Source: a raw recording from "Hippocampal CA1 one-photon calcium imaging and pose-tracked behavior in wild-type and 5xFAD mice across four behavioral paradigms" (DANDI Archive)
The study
A collection of 201 miniscope sessions from 47 mice, in open fields and a contextual fear task, made for asking how CA1 cells represent place, movement, objects and context across days, genotypes and treatments.

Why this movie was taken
It is the memory test of a wild-type female, 11 months old, freely moving. She explored the chamber 14 days earlier; 7 days earlier she got a footshock there, then MK-801 (NMDA-receptor blocker, 0.3 mg/kg). No shock or injection today. GCaMP6s (AAV, CAG promoter) brightens as calcium rises. Left: fluorescence through a GRIN lens, fixed contrast. Right: local dF/F above each pixel's 30th percentile, diffuse background removed, black 0 to white +13.7%; field-wide changes show only on the left. Pixels 2.5 µm. The clip (0-59.43 s, 178 frames, about 0.34 s apart) starts 142 s into the session; each frame averages 10 raw frames, blurring fast events. Rigid motion correction only; bleaching uncorrected. Scored freezing (s): 1.4-2.8, 9.7-10.8, 17.1-19.1, 20.2-21.7, 24.8-27.2, 28.6-30.5, 30.9-33.4, 35.5-37.3, 38.0-42.5, 43.3-44.7, 45.0-47.2, 47.9-53.3. The excerpt was not chosen for its content.

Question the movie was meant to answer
Where and when does CA1 calcium change during re-exposure to the chamber, and does it relate to freezing or movement?

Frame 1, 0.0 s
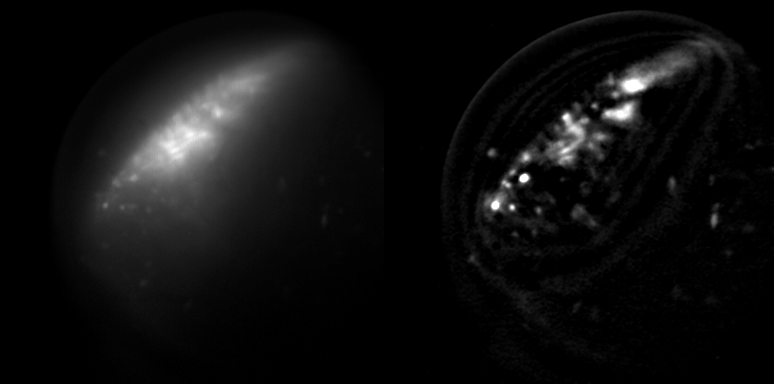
This is hippocampal CA1, where pyramidal neurons pack their cell bodies into a thin layer and receive input from CA3 and entorhinal cortex. When a cell fires, often in a burst, calcium enters through voltage-gated channels and GCaMP6s brightens, then fades over a second or more, so the signal trails the spikes. In other work, subsets of CA1 cells fire for particular places and contexts, and inhibition keeps most of them quiet at any moment. The mouse is back where she was shocked a week ago, after which she received MK-801, which could have weakened stabilisation of that memory. Her freezing bouts let us ask whether CA1 activity follows immobility, movement or neither.

At this moment she is not scored as freezing, and CA1 is already active in a local, uneven way. Raised calcium is concentrated along one oblique band, probably where labelled cells are dense and in focus. At its lower end, compact spots are probably single somata; the broader patches in its middle and upper parts probably mix overlapping cells, dendrites and out-of-focus neuropil. CAG is not neuron-specific, so interneurons or glia could contribute. Tissue away from the band shows little signal, but weak expression or poor focus there could hide activity.

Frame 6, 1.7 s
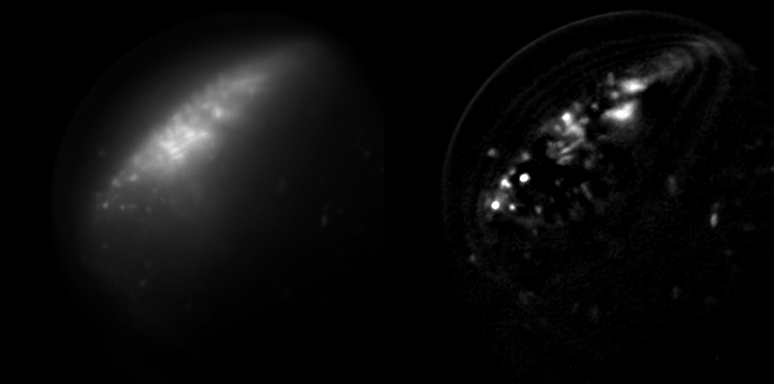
CA1 activity falls as a whole over these 1.7 s, while a few cells hold or gain. Raw fluorescence drops about 9% along the band and proportionally more away from it, and the middle of the band and the diffuse upper end fade together. That fits cells firing less while GCaMP6s unbinds calcium as pumps and exchangers clear it. The dimming also reaches tissue without resolved cells, so neuropil, out-of-focus cells or a focus change could share in it.

Against that decline, one small, probable soma near the lower end brightens from about 1.0 s and stays bright, with a matching local rise in raw fluorescence, suggesting fresh firing in that cell. The lower of the two upper patches dips and recovers only relative to its surroundings; its raw signal keeps falling, so it need not contain new firing. The two brightest lower somata stay at the display ceiling, where changes could be hidden.

Freezing is scored only from 1.4 s, and both the decline and the small soma's rise began earlier, so neither is a response to immobility. Body motion averages 203 (arbitrary units) over 0-2 s, too coarse to show when the mouse slowed. Fine streaks below the band appear briefly around 0.7-1.3 s; they may be processes, or a slight tissue shift.

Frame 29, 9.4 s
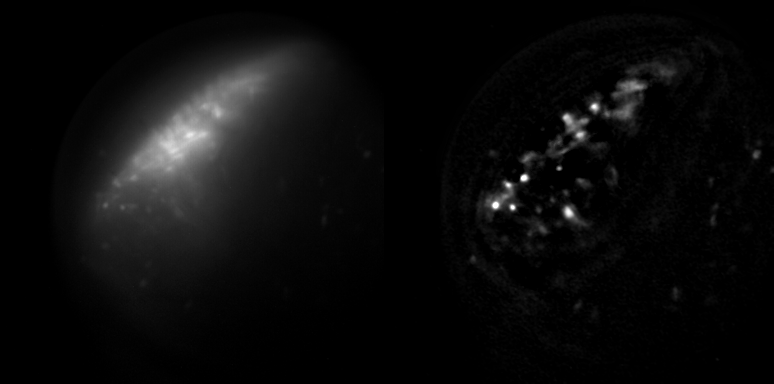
A new group of CA1 cells is recruited after the first freezing bout ends, then quiets at different rates. Between 3.0 and 4.4 s, calcium jumps in two probable somata in and just above the middle of the band, with surrounding signal also rising. By 5.4 s a small soma just below the band and a patch with a tapering tail farther below have joined. The tail may be a dendrite filling with calcium.

The small soma has lost more than half of its signal by 9.4 s but is not silent, while the two band cells decline slowly, probably because occasional firing continues. The tailed cell dims, then brightens again by 9.4 s, suggesting a second burst. The lower-end soma that was at ceiling also dims by 8.1 s and partly recovers.

The decline to 8.1 s happens without scored freezing, so activity does not simply follow non-freezing. Body motion fits somewhat better: it averages 74 over 2-4 s, 207 over 4-6 s, 88 over 6-8 s and 206 over 8-10 s, so recruitment, fading and the tailed cell's return roughly parallel it. The match is loose, because the first jump at about 3.4-4 s falls at the edge of the quiet bin and the band as a whole does not recover after 8 s. The second rise precedes the 9.7 s bout. The earlier fine streaks persist to 3.0 s, favouring processes over a momentary shift.

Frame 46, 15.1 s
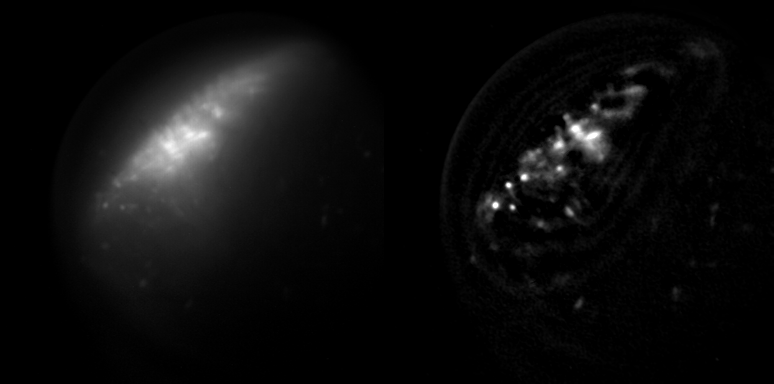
CA1 activity thins out around the second freezing bout, then returns in two steps, ending in a sudden group recruitment. From 9.4 to 11.4 s, the tailed cell and much of the band lose calcium, consistent with reduced firing. The small soma just below the band does the opposite: dim at 9.4 s, it climbs from 9.7 s, within a frame of freezing onset (9.7-10.8 s), is bright by 10.1 s and stays so to about 12 s before fading. One such coincidence cannot show that it prefers immobility, especially as it was also active outside freezing at 5.4 s.

By about 12.5 s a cluster in the lower-middle band activates, peaking near 13.8 s and then slowly losing signal. Between 14.1 and 15.1 s, a larger mid-band group lights up, with bright cores inside a broad glow. The raw fluorescence rises there too, by about 15%, so this is not just background subtraction. Several overlapping cells and their neuropil probably fired together, perhaps at a particular place or in a brief network burst. No freezing is scored then, and the next bout starts 2 s later. Body motion averages 123-145 from 10 to 16 s with no jump at the recruitment, so a burst of movement is a poorer explanation.

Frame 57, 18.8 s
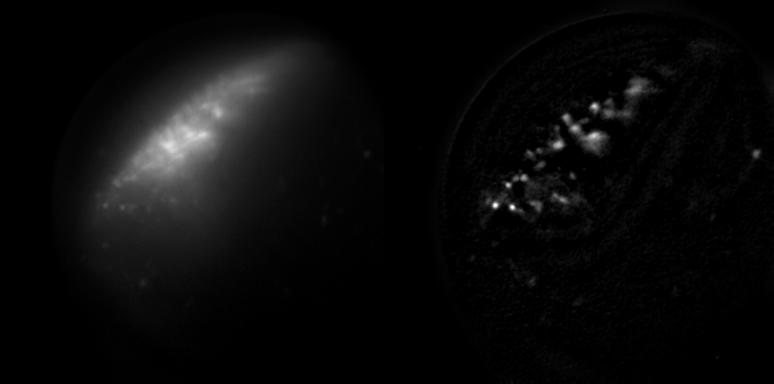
The mid-band group recruited at 15.1 s plateaus from about 15.4 to 16.8 s and then decays over roughly 2-3 s, with its members going separate ways. The lower-middle cluster was already fading and has lost about half of its peak signal by 16.5 s, whereas the large mid-band core holds longer and is still raised at 18.8 s. This slow tail fits GCaMP6s clearance with some continued firing. The soma just above the group, one of the two recruited at 3.0-4.4 s, brightens again by 15.4 s and remains bright, so the same cell can be called up repeatedly. The diffuse upper end rises, then fades by 18.8 s, leaving a compact patch just below it. The brightest lower-end somata persist, though the one nearest the band dims by 18.5 s.

The core dims slightly before freezing starts at 17.1 s, but its steepest fall runs from 16.8 to 17.5 s, across the onset. The decay could therefore accompany slowing and immobility, or simply follow the end of a burst; one event cannot separate these. Activity persists well into the bout, but lingering indicator signal makes this weak evidence for firing during freezing. An isolated spot far from the band brightens near 18.8 s. It lit at much the same place between about 6 and 12 s, which favours a cell that fires intermittently, though slight tissue movement may contribute.

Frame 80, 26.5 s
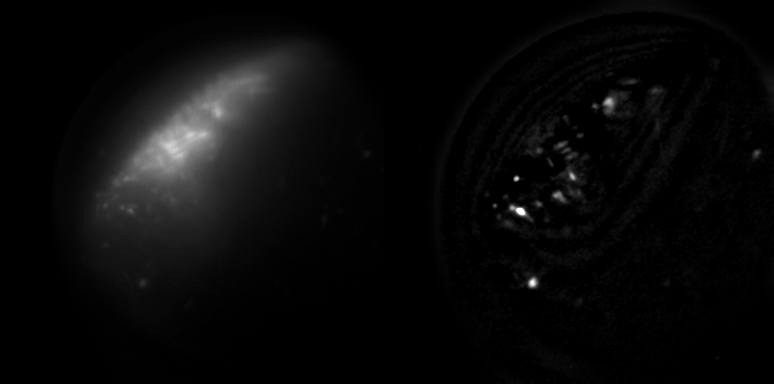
CA1 activity shifts from the broad mid-band population to a few strongly active cells, some firing while the mouse is still. The soma above the mid-band group peaks near 20.1 s, between bouts. By 21.5 s, during freezing, it and most of the band have lost calcium. A mid-band patch then rises abruptly between 21.5 and 21.8 s, just as freezing ends (21.7 s), and fades over about 2 s. Raw fluorescence in its core rises with it by about 12% while the displacement of the tissue under the lens stays nearly constant, so this is probably a real group burst despite its striped look.

At 24.8 s a cell beside the lower-end soma jumps to ceiling, with a short tail that may be a dendrite filling with calcium. Nearby somata hold their positions, so this is probably a separate cell bursting. Its onset falls within one frame of freezing onset (24.8 s), too close to say which came first. The small soma above it was already rising by 23.8 s.

A soma well below the band is dim at 25.2 s but bright at 26.5 s: a rise within freezing, better evidence for firing during immobility than lingering signal. A compact core higher in the band also brightens at about 26 s, in the same bout. The isolated spot persists, favouring a cell.

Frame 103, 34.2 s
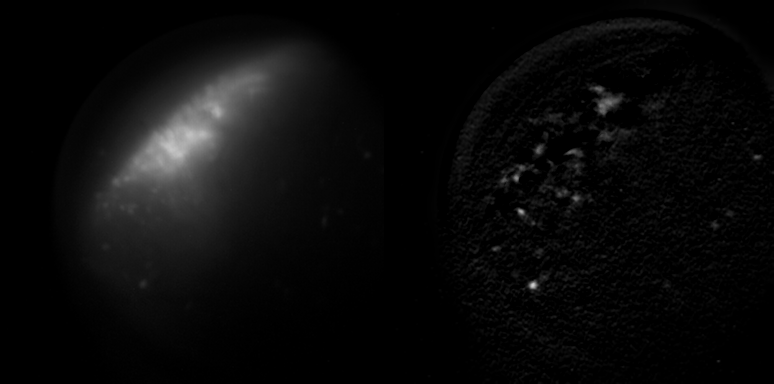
CA1 recruits another group of cells while the mouse is still, so immobility here does not mean network silence. Between 29.2 and 30.2 s, inside the 28.6-30.5 s bout, calcium rises in a compact upper-mid-band core and several small somata near and below the lower end, while the broad mid-band patch strengthens within one frame and rises in raw fluorescence too. The tailed cell keeps its position, which argues against simple sideways tissue movement, though a focus change could contribute to the broad patch. In other work, CA1 populations fire together in sharp-wave ripples during immobility; that is possible here, but ripples are far too brief for this imaging to identify.

The members then diverge. Most of the lower somata fade by 31.6 s, whereas the core and patch persist into the next bout and weaken by 32.9 s. A further compact spot lights up beside the patch at about 32 s, also during freezing. The tailed cell stays at the display ceiling until about 32 s, but its raw signal has been declining since about 25.5 s, as if its burst were followed by slow clearance with some continued firing. By 34.2 s, after freezing ends, the core is nearly gone, but fine texture across the whole field suggests renewed tissue motion, so part of that loss may be optical.

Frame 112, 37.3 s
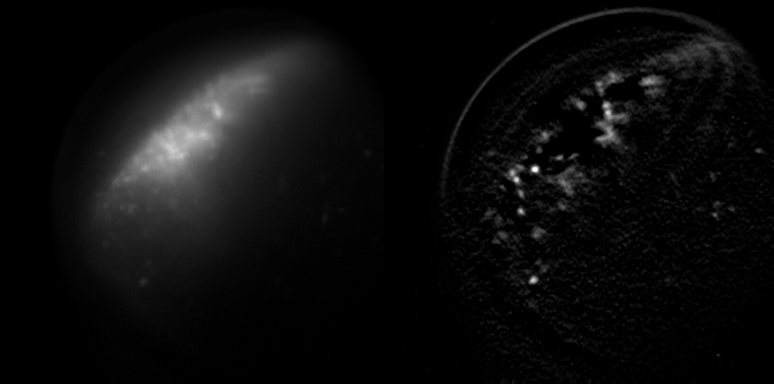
One CA1 cell begins strong firing while the mouse is still. A compact soma near the band's lower end jumps to the display ceiling between 35.6 and 36.3 s, inside the 35.5-37.3 s bout, and stays bright to its end. Its neighbours do not rise with it, and such an isolated, abrupt rise fits a burst in one cell better than tissue motion. A second lower-end soma had brightened earlier, by 34.9 s, while no freezing was scored, and weakens after 35.6 s, so neighbouring cells are active on opposite sides of freezing onset.

Higher in the band, the core brightens again by 36.9 s with a striped patch beyond it, both also during freezing. The lens rim appears at the same moment, and the soma well below the band has shifted slightly since 34.2 s, so movement or refocusing could explain much of this upper rise. The tailed cell stays dimmer than at its earlier peak, suggesting its bursting has not resumed.

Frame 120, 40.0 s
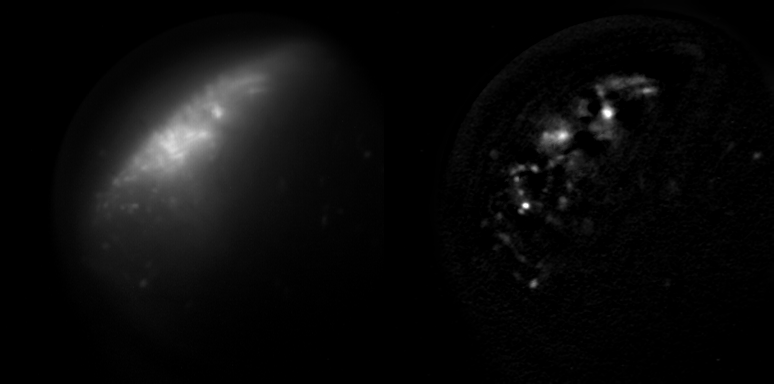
CA1 activity passes from one small set of cells to another as a long freezing bout begins (38.0 s). The lower-end soma that burst in the previous bout stays at ceiling to 38.3 s, then loses most of its calcium by 40.0 s, consistent with reduced firing. A soma just below it, beside a weaker neighbour, rises between 38.3 and 38.9 s to the ceiling and stays there: another cell starting to fire during immobility.

Higher up, the core brightens by 38.3 s, too close to freezing onset to order, and remains bright at 40.0 s. The lens rim has faded by 39.6 s, so this sustained signal favours real firing over the motion I suspected at 36.9 s. The mid-band patch climbs more gradually and is strongest at 40.0 s, probably several overlapping cells, while the striped upper patch peaks near 38.6-38.9 s with the rim visible, so motion may contribute there. Staggered timing argues against a single shared freezing signal.

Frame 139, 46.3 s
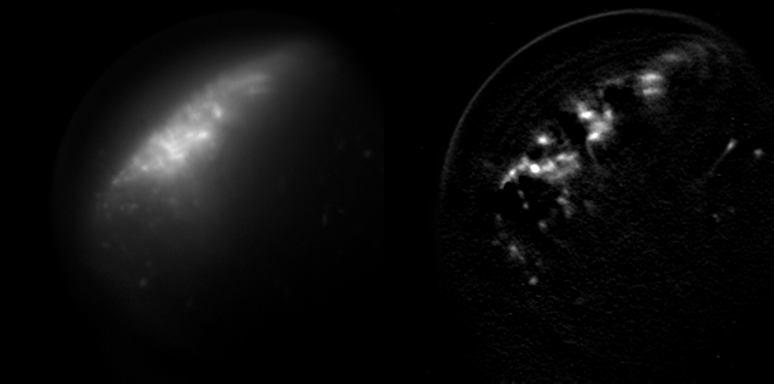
CA1 recruits a stronger burst deep into a freezing bout, well after its 38.0 s onset, and in a cell already seen. Between 41.3 and 42.0 s the lower-end soma that burst at about 36 s jumps to the display ceiling again with dimmer neighbours beside it, and the raw fluorescence rises in the same spot, to well above its earlier level, so this is probably a real burst. Both of its bursts began during freezing. Its signal outlasts the brief freezing gap (42.5-43.3 s) and the start of the next bouts. The display ceiling hides a decline, however: raw contrast falls steadily from 42.3 s and has lost more than half of its rise by 46.3 s. So slow a fall suggests an initial strong burst with some continued firing, regardless of these short behavioural switches. Meanwhile the soma just below and the core, both bright at 40.0 s, lose calcium by 43.0 s.

Far from the band, a cell body with a thin process appears from about 40.3 s, nearly vanishes at 44.3 s and returns by 45.7 s, suggesting intermittent activity or shifting focus. At 46.3 s, during freezing, the upper-mid-band patch strengthens abruptly and a curved process emerges below it. Raw fluorescence of the patch rises about 9%, but the lens rim brightens too, so movement may explain part of this rise.

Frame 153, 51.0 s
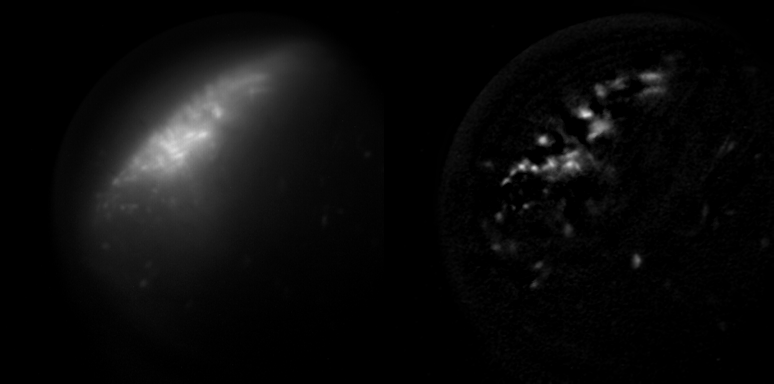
CA1 activity settles during the long freezing bout that starts at 47.9 s, but individual cells keep being recruited. The lower-end soma that burst at about 41.6 s goes on fading smoothly: its peak leaves the display ceiling only at about 50.4 s, and its raw signal shows no abrupt end to firing. The chain of small cells beside it stays active until about 50.4 s. The neighbouring patch toward mid-band gains calcium by 49.4 s and partly holds it. A small soma below the band appears at about 49.7 s and is weaker at 51.0 s, when another, farther below, appears abruptly. A faint raw-fluorescence spot matches this last cell, so it probably began firing during immobility.

The striped upper patch peaks at 47.0 s, when tissue displacement under the lens is largest, then declines more slowly than the displacement does, so motion probably inflated a partly real rise. The curved process disappears too, which leaves its signal doubtful. The upper-mid-band patch, in contrast, stays raised for 2-3 s after the tissue settles, favouring real firing there. Fading of the distant cell with its process could be reduced firing or defocus. The brief freezing gap (47.2-47.9 s) brings no clear shared response.

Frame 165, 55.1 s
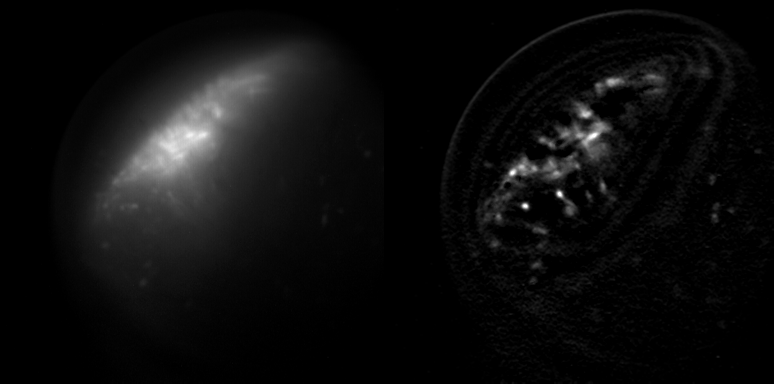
CA1 shifts from a few firing cells to broader recruitment as the last scored freezing bout ends at 53.3 s. The soma below the band's lower end that burst at about 38.6 s jumps to the display ceiling again between 52.7 and 53.1 s, while the mouse is still frozen and before the lens rim is prominent, so this is probably a true burst. Both of its bursts began within freezing. The lower tip of the chain also brightens, most clearly at 53.7 s.

Between the lower-middle group and the mid-band patch, a thin bridge changes little until 53.1 s and gains calcium from about 53.4 s, so its build-up coincides with the end of freezing. By 54.4 s it contains a bright core with a surrounding glow, matched in raw fluorescence, and a soma with a tapering process lights up below the band. Several cells probably fire together here, perhaps as movement resumes, but the rim and fine texture strengthen simultaneously, so refocusing may add to the rise.

The distant cell that appeared at 51.0 s fades by 54.4 s, consistent with a brief burst followed by calcium clearance.

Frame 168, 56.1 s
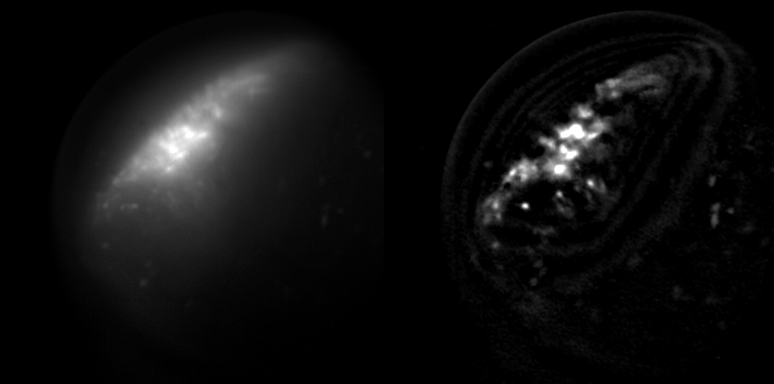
CA1 recruits a dense mid-band group about 2 s after the last scored freezing bout ended. The upper core of this group brightens first, by 55.4 s. By 55.7 s that core, a pair of spots beneath it and a compact soma at the group's lower edge have reached or neared the display ceiling, and they hold there to 56.1 s. Such a fast rise and plateau fit several cells bursting within a few hundred milliseconds of each other, with GCaMP6s still calcium-bound.

Raw fluorescence rises in the same place while the lens rim weakens, so refocusing is a poorer explanation here than it was at 54.4 s. The response is also selective: the tapering-process soma below the band dims and the neighbouring small soma stays bright, while another spot nearby appears by 55.7 s.

Like the recruitment at 15.1 s, this one falls outside freezing. The mouse is moving again: body motion averages 229 over 54-56 s after 60 or less from 36 to 54 s, so movement, or the place it leads to, is a real candidate. However, the group recruited at 30.2 s during immobility argues against a simple rule.

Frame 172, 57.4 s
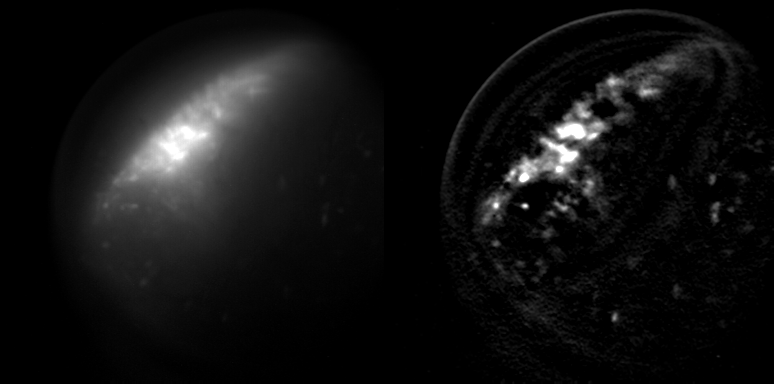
CA1 sustains the mid-band burst and spreads recruitment along the band, with no freezing scored. The upper core stays at the display ceiling throughout, as expected if its cells keep firing or GCaMP6s is still calcium-bound. Beneath it, the paired spots merge into a larger bright patch with an oblique arm by 57.4 s, while the compact soma at the group's lower edge shrinks, so members of the group are already diverging.

Two cells from the start of the clip now return. The lower-end soma that was brightest over the first 20 s climbs from about 55.4 s and reaches ceiling by 56.8 s. The second of those bright lower somata then jumps to ceiling between 56.8 and 57.1 s and holds there, while the soma below the band barely changes; such a local rise favours a real burst. Both were bright while the mouse moved early on and mostly dim during the long stretch of freezing, which would suit movement- or place-related cells. A distant cell also appears at 57.4 s, with a faint spot in raw fluorescence.

The lens rim and fine texture strengthen from 56.8 s, so tissue shift may explain the streak emerging in the upper patch. The tapering-process soma, however, fades steadily from 55.4 s, before that shift, as expected when calcium clears after a burst. Staggered onsets suggest successive recruitment, with body motion high (427 over 56-58 s), rather than one synchronous event.

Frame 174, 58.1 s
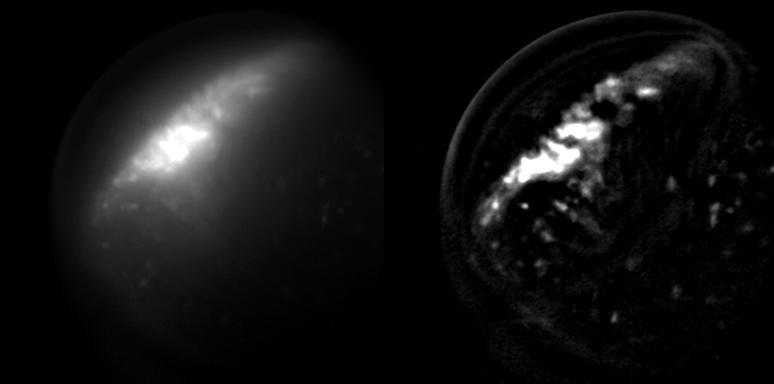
CA1 recruitment now fills the gap between the lower-middle soma and the mid-band group, with no freezing scored. At 57.4 s these were separate foci with moderate signal between them. By 57.8 s the intervening tissue reaches the display ceiling, and by 58.1 s the lower-middle stretch is one continuous bright strip, while the upper core widens along the band. So many cells probably fired within about 0.7 s of each other, adding neuropil and out-of-focus signal that hides individual somata. Shared input from CA3 or entorhinal cortex could drive this, perhaps with movement or place, but the movie cannot identify the source.

Raw fluorescence rises strongly in the same stretch while the fine field-wide texture eases, so tissue shift alone is a poor explanation. The response remains selective: the small soma below the band loses calcium, and the distant cell from 57.4 s dims. Oblique streaks emerging below the band may be processes, but slight motion could produce them too.

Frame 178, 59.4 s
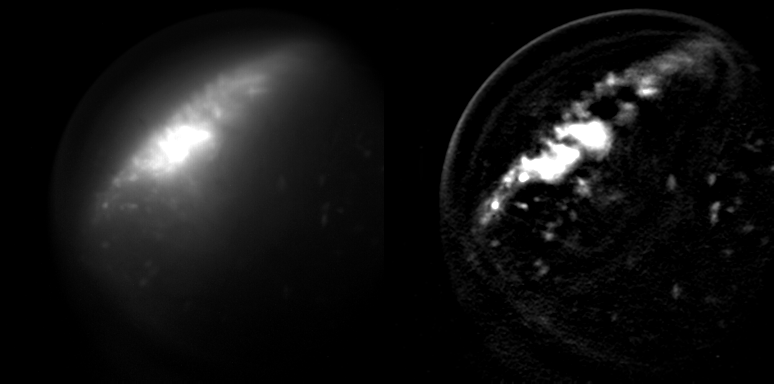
CA1 holds its largest burst of the clip, and recruitment moves to one more spot before levelling off. Between 58.1 and 58.8 s, the side of the upper mid-band core facing the tissue below the band swells into a rounded patch at the display ceiling, which then holds to 59.4 s. Raw fluorescence brightens and broadens there too, so one or more additional cells probably fired. The burst at ceiling now covers about 0.01 mm², some 0.2 mm along the band. The lower-middle strip stays at ceiling, as expected with continued firing or slow GCaMP6s clearance, but by 59.4 s its lower edge resolves into a distinct soma as the surrounding glow eases. Raw fluorescence is also clipped in the burst's centre, so its true peak is hidden; along the band it stops rising by 59 s and eases slightly.

The oblique streaks below the band fade by 58.8 s while the main burst persists, so any slight motion behind them does not explain that burst.

No freezing is scored after 53.3 s, and body motion reaches its highest value of the clip here (572 over the last bin), so this strong recruitment accompanies movement, though a place or a network burst could drive it. Yet cells also began firing within several freezing bouts: in this clip, CA1 activity follows neither state simply, and the excerpt alone cannot show whether shock memory shapes it.

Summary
CA1 pyramidal cells, driven by CA3 and entorhinal input and restrained by inhibition, are active in changing subsets. GCaMP6s reports their bursts as quick rises and slow decays. Signal came mostly from one oblique band, where probable somata overlap with neuropil. Groups were recruited at 3.0-4.4 s and 14.1-15.1 s, between freezing bouts, at 21.8 s, as a bout ended, and at 29.2-30.2 s, within a bout; their members then faded at different rates. During the frequent freezing from 35.5 to 53.3 s, individual cells took turns and some repeated: one lower-end soma burst at about 36 s and again, more strongly, at 41.6 s, decaying over the next 9 s; another, below the band's lower end, burst at about 38.6 and 53.1 s. All four of these bursts began during freezing. As the mouse began to move again, a mid-band group ignited at 55.4-55.7 s. Two lower somata that had been bright over the first 18 s returned by 57.1 s, the tissue between the foci filled by 58.1 s, and the burst was still at the display ceiling at 59.4 s, the strongest raw-fluorescence rise of the clip.

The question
Partly. Where and when are fairly clear: changes are local, mainly in the middle and lower band, and staggered, with the largest at 55.4-59.4 s. The relation to freezing is not simple. Cells began firing within bouts (26.5, 30.2, 36.3, 38.9, 41.6 and 53.1 s), so freezing is not CA1 silence, and before 54 s raw band fluorescence was nearly the same in and out of freezing. Body motion gives a suggestive but unproven link. It was moderate early (74-207 over 0-16 s), mostly low from 18 to 54 s, then rose to 229, 427 and 572, and active area was larger in the first and last stretches. But without the last 6 s the correlation is weak (about 0.2-0.3), shifting the traces in time often gives as good a match, and a brief movement at 34-36 s recruited little. Two-second motion bins, no position, slow indicator decay and one minute of data limit inference. Residual shift within the band was small, well under a cell width, so lateral motion does not explain the main bursts; focus changes could still contribute. Nothing here isolates shock memory or MK-801.

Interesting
1. The final burst reached the display ceiling over about 0.2 mm of band, with separated foci appearing before the gap filled. It could be place- or movement-related co-firing, or abnormal activity. AAV-expressed GCaMP under another promoter can cause plateau-like hippocampal calcium microwaves 200-300 µm across, moving at 5-25 µm/s [PMC11265795]. Size and plateau fit, but spread between the first foci, about 150 µm in 1.7 s, is much faster, and filling between foci weakens a simple wave. One-minute clips from another session of this mouse and from another mouse showed no rise this large. I am confident of the burst, not its cause. Test: full-rate data, tracked position, local field recording and lower viral dose.

2. Close lower somata split into sets. Two were at ceiling over much of the first 18 s and after 57 s, while the mouse moved; others burst at 24.8-53.1 s, during freezing or at its onset. They could have different state or place tuning, with only two movement epochs to judge by. Moderately sure they are distinct cells. Test: extract single-cell traces and compare with position, motion and freezing across sessions.

3. Several distant spots are bright at 0.0 and 59.4 s and faint during freezing. Their signal follows body motion more closely than most of the band does, yet they stay faint at 37 and 47 s, when tissue shift under the lens was largest but the mouse was frozen. That makes lens shift alone a weak explanation and leaves movement-active cells or a posture-linked focus change. Test: head accelerometry and a calcium-independent reference fluorophore.

